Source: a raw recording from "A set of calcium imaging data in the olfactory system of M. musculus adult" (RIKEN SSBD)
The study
In vivo two-photon GCaMP imaging of the adult mouse olfactory system, from sensory neurons to mitral/tufted (M/T) cells. The collection compares activity during nasal airflow (natural breathing, artificial sniffing or continuous flow) and during odors at several dilutions.

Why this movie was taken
It is one of a series pairing guaiacol or acetophenone with periodic or continuous airflow; here, guaiacol 1:1000 with periodic airflow, one artificial sniff per 0.6 s (all inferred from labels and signals). The tissue is olfactory bulb, M/T cells, inferred to be dendrites in glomeruli; GCaMP variant not recorded. Both panels show the same 509 x 24 µm strip, 0.66 µm per pixel. Top: fluorescence (gray). Bottom: dF/F against the mean of 47-52 s, which lies inside the movie: black no change, red +30%, yellow +80%, white +150% or more, blue -25%, cyan -50%. 207 frames, 0.106 s apart, each the mean of 3 scans (about six frames per sniff), cover 47.0 to 68.8 s of a 76 s recording. Odor onset, about 54 s, is inferred; no stimulus or breathing trace exists. The map is blurred (4 µm); motion and bleaching are uncorrected. The recording was not chosen for its content and may be uneventful.

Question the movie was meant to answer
How does fluorescence along the strip vary over time and place with periodic airflow, and does it differ once odor is presumed present?

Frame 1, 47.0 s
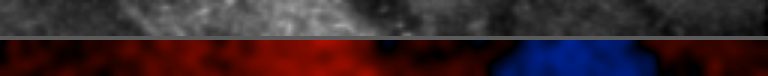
Mitral and tufted cells carry the olfactory bulb's output, and this strip probably crosses their GCaMP-filled dendritic tufts in several glomeruli. In each mouse glomerulus, axons of sensory neurons expressing one odorant receptor release glutamate onto these tufts, while periglomerular and other interneurons inhibit them. Calcium entering during synaptic drive and spiking brightens GCaMP, which follows firing with a lag. Sensory neurons also respond to airflow itself, to a degree that varies with their receptor, so airflow alone can pace the glomeruli [PMC13116878]. The experiment asks whether guaiacol, presumed to arrive near 54 s, changes the pattern set by one artificial sniff every 0.6 s.

Now, before the presumed odor, the glomeruli are not in a common state. The brightest tuft region, about 170 µm long and so perhaps more than one glomerulus (the median mouse glomerulus is near 78 µm across [PMC12686850]), sits about 12% above its 47–52 s mean. Beyond a dim gap, probably a border of cell bodies or a vessel, and a smaller tuft territory near its mean, a middle territory about 100 µm wide lies about 11% below its mean, with fairly sharp edges. Such domain-wide, opposite deviations suggest that tufts within a glomerulus share input and that different glomeruli occupy different sniff phases. Slow drift in activity, or tissue motion, could also produce them; a single frame cannot separate these.

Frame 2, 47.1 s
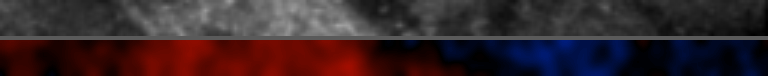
The low territory's tufts are moving back toward their mean calcium level, while the tissue beyond them dips. Within about 0.1 s, one-sixth of a sniff, the deficit there shrinks from about 11% to 7%, most clearly along the side away from the bright tufts. The adjacent strip end slips from about 5% above its mean to 3% below. The bright tuft region stays elevated, at about 14%, so the whole strip is not rising or falling together.

Probably sensory input from the airflow, or release from inhibition, is raising calcium in the low tufts, while drive to the tufts at the strip end has ended and their GCaMP signal decays. Changes this fast make slow drift a poorer explanation than it first seemed. The bright region's borders stay in place, arguing against a large sideways shift, but small movement in depth remains possible. The changes are small and rest on a single step, so whether they follow the sniff needs a repeat about 0.6 s later.

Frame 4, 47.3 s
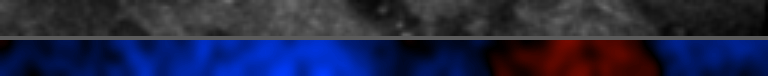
The two main tuft territories have swapped states within about 0.2 s, a third of a sniff. Calcium in the brighter tufts falls together across the whole region, from about 14% above its mean, through the mean, to about 17% below. The formerly low middle territory, still about 100 µm wide, meanwhile climbs to nearly 10% above. The tissue at its far end stays low and falls a little further, to about 10% below, so the rise stops at a fairly sharp border, as expected if tufts within one glomerulus share their input.

The falling tufts have probably lost sensory drive after an earlier airflow response, perhaps helped by interneuron inhibition, while GCaMP unbinds calcium. The rising tufts are probably receiving drive later in the sniff. The opposite swings support a phase difference between glomeruli and make slow drift unlikely as the main cause. The tissue's texture stays in place, arguing against sideways motion, although a fall this fast could include some movement in depth. No full cycle has yet been seen.

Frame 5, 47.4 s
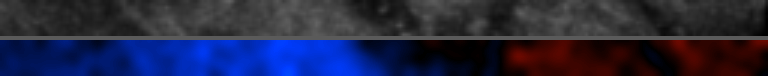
The tufts at the far end of the strip now join the rise, about 0.1–0.2 s after their neighbours. Within one frame they go from about 10% below their mean to 6% above, while the middle territory has levelled off at 7–9% above. A narrow, dim seam between the smaller and middle territories stays near or slightly below its mean, as expected if it is a border, perhaps of periglomerular cell bodies, between separate glomeruli.

The staggered rise suggests that these glomeruli receive drive at different delays within one sniff, perhaps because their sensory neurons differ in airflow sensitivity or their local inhibition lifts at different times. The far end is dim, so its percentage change is less certain.

The bright tufts are about 20% below their mean; their fast fall has nearly stopped, probably because they are near a trough. With one region low while two rise, uniform brightness drift cannot explain the pattern, though uneven depth motion still could.

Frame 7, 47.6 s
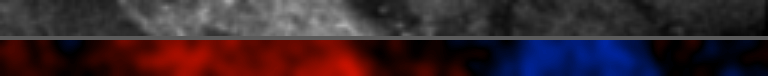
The tufts have come back to roughly their starting state after about 0.6 s, one inferred sniff period, so this is the first full cycle. Calcium in the bright tufts climbs from about 20% below their mean, through it, to about 15% above within 0.2 s, rising nearly together across the region. The middle territory meanwhile drops from about 7% above to 12% below. The far-end tufts lag again, staying about 5% raised for another 0.1 s before settling near their mean.

The next airflow pulse has probably excited the bright tufts' sensory neurons, whose glutamate drives synchronous calcium entry. The middle tufts may be losing their later drive, or be inhibited by interneurons that the same pulse recruits. Negative values alone do not show inhibition, because the reference is a mean over whole sniffs. The return strengthens sniff pacing, but one cycle is not proof, and airflow-locked depth movement remains possible.

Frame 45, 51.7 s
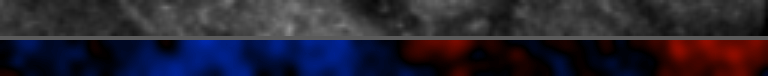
The glomeruli have kept essentially the same airflow-linked cycle after about 4 s, so the pattern before the presumed odor is stable. In every 0.6 s sniff, calcium in the bright tufts peaks about 15–20% above their mean, falls to about 20% below, and recovers. The middle territory still runs nearly opposite, about 12% either way and half a cycle apart, and the far-end tufts again rise 0.1–0.2 s after it.

The smaller tuft territory between the dim gap and the middle glomerulus has a weaker cycle, only about 5% either way, timed shortly after the far end and just ahead of the bright tufts: it and the far end are both raised while the bright tufts recover and the middle sits near its mean. Because these two are separated by a differently timed glomerulus, a wave sweeping along the strip fits poorly. Glomerulus-specific delays, set by sensory input and local inhibition, fit better. The repeats strengthen sniff pacing, though depth movement locked to airflow would repeat too.

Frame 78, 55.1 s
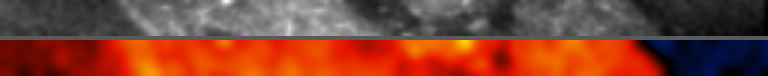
The tufts now respond far more strongly than airflow alone made them, probably because guaiacol has reached receptors feeding several of these glomeruli. From slightly below their mean, the bright tufts jump to about 80% above within 0.1 s, then peak near 120% at their usual point in the sniff. The smaller territory follows about 0.1 s later, averaging nearly 70% and reaching about 95% in its most responsive part. The middle glomerulus first dips as in its airflow cycle, then climbs to about 55% roughly 0.2 s after the bright tufts peak, close to its own usual phase. Differences in receptor affinity, local inhibition or the timing of sensory input could produce these delays; in other mouse bulbs, odor onsets of periglomerular-layer cells spread over about 150 ms and cluster by glomerulus [PMC6397951].

Near the end of that first odor sniff, the bright tufts have fallen but remain about 40% up and the middle about 45%, so calcium has not cleared as before. Continued firing or slow GCaMP decay could hold it up. The far-end tufts stay 5–10% low and miss their expected airflow rise, suggesting lateral inhibition along with weak guaiacol drive. Their divergence from the smaller territory shows that similar airflow timing did not mean similar odor tuning. Depth movement alone fits this large, glomerulus-specific response poorly.

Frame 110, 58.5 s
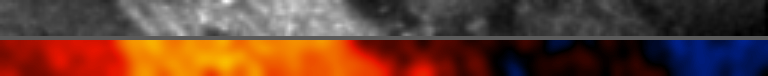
The odor-evoked activity has narrowed to mainly the bright tufts, which have settled into a strong rhythm locked to the inferred sniff. Their calcium has cleared to within about 20% of the pre-odor mean between sniffs ever since the second one, and climbs within 0.2–0.3 s to 105–110%, a swing nearly three times the airflow-only one, so guaiacol is probably still driving their sensory neurons on each pulse. Since they can drop from about 90% to below 20% in 0.2 s, slow GCaMP decay alone poorly explains the earlier failure to clear; continued firing fits better.

The middle glomerulus kept its large response for only one sniff and runs nearly opposite to the bright tufts, from about 20–25% up when they are lowest to 5–10% down near their peak. The smaller territory has fallen over about three sniffs to 5–15% up. Receptor adaptation, weaker transmitter release or growing interneuron inhibition could cause these losses. The far-end tufts regain a brief rise about 0.1 s after the middle's, mostly weaker than before odor, so any suppression there is incomplete.

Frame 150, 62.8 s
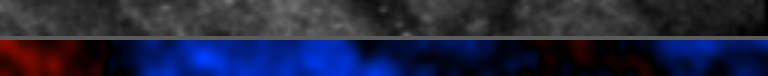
The bright tufts have lost the odor rhythm, fallen well below their pre-odor calcium level, and only then resumed an airflow cycle. After large peaks on every sniff up to 60.1 s, they cross their mean near 60.5 s and sink to nearly 40% below by 61.2 s. They skip one sniff altogether and show a weak peak on the next before the rhythm returns at about 62 s. Their swing is then near its airflow-only size but centred lower, from about 35% below their mean up to only about that mean. The middle and far-end tufts keep cycling throughout, about 10% either way with their usual 0.1–0.2 s delay, so airflow drive never stopped and the failure was local to the strongly driven tufts.

Guaiacol has probably been removed, although strong adaptation with odor still present is possible. Lingering interneuron inhibition or adapted sensory neurons could hold these tufts down. Slow GCaMP decay would leave them high, and uniform bleaching would lower their neighbours too; local depth drift remains possible. Beyond the bright tufts, tissue at the near end, which had risen and fallen with them, stays about 10% up with little airflow rhythm left, perhaps from prolonged excitation or drift.

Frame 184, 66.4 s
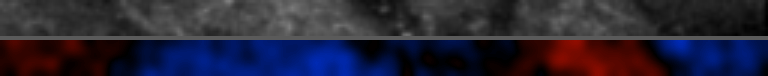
The bright tufts are recovering from their post-odor depression, and the strip is back close to its pre-odor airflow rhythm. Across one inferred sniff their calcium now runs from about 25–30% below their mean to roughly 10% above, whereas 3–4 s earlier it barely reached that mean; the swing itself has grown only slightly, so mainly the baseline has risen. The middle glomerulus still runs opposite, from about 10% down to 20% up, and the far-end tufts still peak 0.1–0.2 s after it.

Recovery over seconds suggests that adapted sensory neurons, or their depressed transmitter release, are regaining strength, or that lingering interneuron inhibition is fading. Habituation after a 30-s odor in anesthetized mice was traced mainly to the sensory neurons and took minutes to recover [PMC4585128], so this briefer dip need not share that cause. The recovery makes odor removal more likely than adaptation to continuing guaiacol, and bleaching, which would not reverse so readily, a poor explanation for the dip. Reversible depth drift is still possible. The near-end tissue remains about 10% up with little rhythm, so its elevation outlasts the deepest part of the dip; its cause is unresolved.

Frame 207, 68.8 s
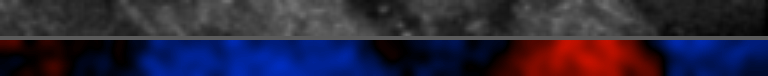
The glomeruli have held their airflow rhythm with little further change over the last 2.4 s, so most of the recovery seen earlier appears to have levelled off. Calcium in the bright tufts runs from about 25% below their mean to 15% above, close to the pre-odor swing but centred about 6% lower. Residual adaptation or inhibition, or mild bleaching, could explain that shortfall. The middle glomerulus still opposes them, from about 10% down to 20–25% up, so its airflow response is now somewhat larger than before odor, perhaps because its inhibition has relaxed. The far-end tufts again peak 0.1–0.2 s after it, followed closely by the smaller territory, as before odor.

The near-end tissue has subsided to a patchy 0–10% up, probably a slow response or drift now fading, but its airflow swing is still much smaller than before odor.

Overall, airflow alone sets repeatable, glomerulus-specific delays. Presumed guaiacol transiently amplifies some glomeruli far more than others, without permanently reordering that timing. Airflow-locked depth movement could still contribute to the small swings.

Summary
Mitral and tufted cells carry the bulb's output. Their tufts probably occupy several glomeruli here, each driven by one receptor type's sensory axons and restrained by interneurons.

From 47.0 to about 54.5 s, presumably under airflow alone, calcium cycled every 0.6 s. The bright tufts swung from about 15–20% above their mean to about 20% below. The middle glomerulus ran nearly opposite, about 12% either way, and the far-end tufts rose 0.1–0.2 s after it.

At about 54.6 s, probably as guaiacol arrived, the bright tufts surged to about 120%. The smaller territory (about 70%) and then the middle glomerulus (about 55%) followed, but the far end did not. The bright tufts did not clear fully after the first odor sniff, but did from the second. The middle's large response lasted one sniff and the smaller territory's faded over about three, leaving mainly the bright tufts, which reached 100–110% each sniff.

Near 60.5 s the bright tufts fell below their mean, to nearly 40% down. They skipped one sniff and responded weakly to the next, while the middle and far-end tufts kept cycling. Their rhythm returned from about 62 s, centred low, and had largely recovered by 66.4–68.8 s.

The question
Fluorescence varies with both time and place, and it differs during presumed odor. Periodic airflow gives a repeating 0.6 s cycle with glomerulus-specific timing: the 47.0 and 47.4 s frames show opposite states, and the 51.7 s frame shows the far end timed apart from the middle. From about 54.6 to 60.4 s, the kymograph line through the bright tufts shows ten much larger peaks at the same spacing, a swing nearly three times the airflow-only one. The 62.8 and 68.8 s frames show depression, then recovery. The order of delays among glomeruli is the same before and after.

The movie answers clearly that the pattern changes, but only partly why. Without stimulus or breathing records, the odor and sniff phase are inferred. A companion trial of the same strip and settings repeats the whole sequence. In another, with continuous airflow, the pre-odor rhythm is absent while the guaiacol surge and later dip remain, which supports airflow pulses as the pacemaker. Sideways movement locked to the sniff is below 0.1 µm, but depth movement locked to the pulses could still contribute to the small swings.

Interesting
1. The bright tufts skipped one sniff and nearly missed another after the odor response, while 20–40% low. Neighbouring glomeruli kept cycling, so the airflow had not stopped. The companion continuous-airflow trial shows a similar dip, so it is not only a missing airflow response. Adapted sensory neurons, reduced transmitter release or lingering inhibition could cause it. I am confident of the dip, not the cause. Imaging sensory axons alongside tufts, with and without GABA-receptor block, would separate these.

2. The middle glomerulus peaked about 0.2 s after the bright tufts on the first odor sniff, close to its own airflow phase, so odor enlarged its response for one sniff without clearly shifting its timing. The continuous-airflow trial shows a similar lag of about 0.3 s during odor, so the delay probably belongs to the glomerulus's input or circuit rather than to airflow sensing alone. I am fairly sure of the sequence and unsure of the mechanism. Changing sniff rate and odor concentration would test it.

3. Near-end tissue rose with the bright tufts during odor, then stayed about 10% up at 62.8–66.4 s with its airflow rhythm largely lost, and faded by 68.8 s. Both guaiacol companions show the same slow elevation, which makes random drift unlikely and prolonged excitation more plausible; my confidence in the cause is low. Odor-free controls and depth tracking would tell.

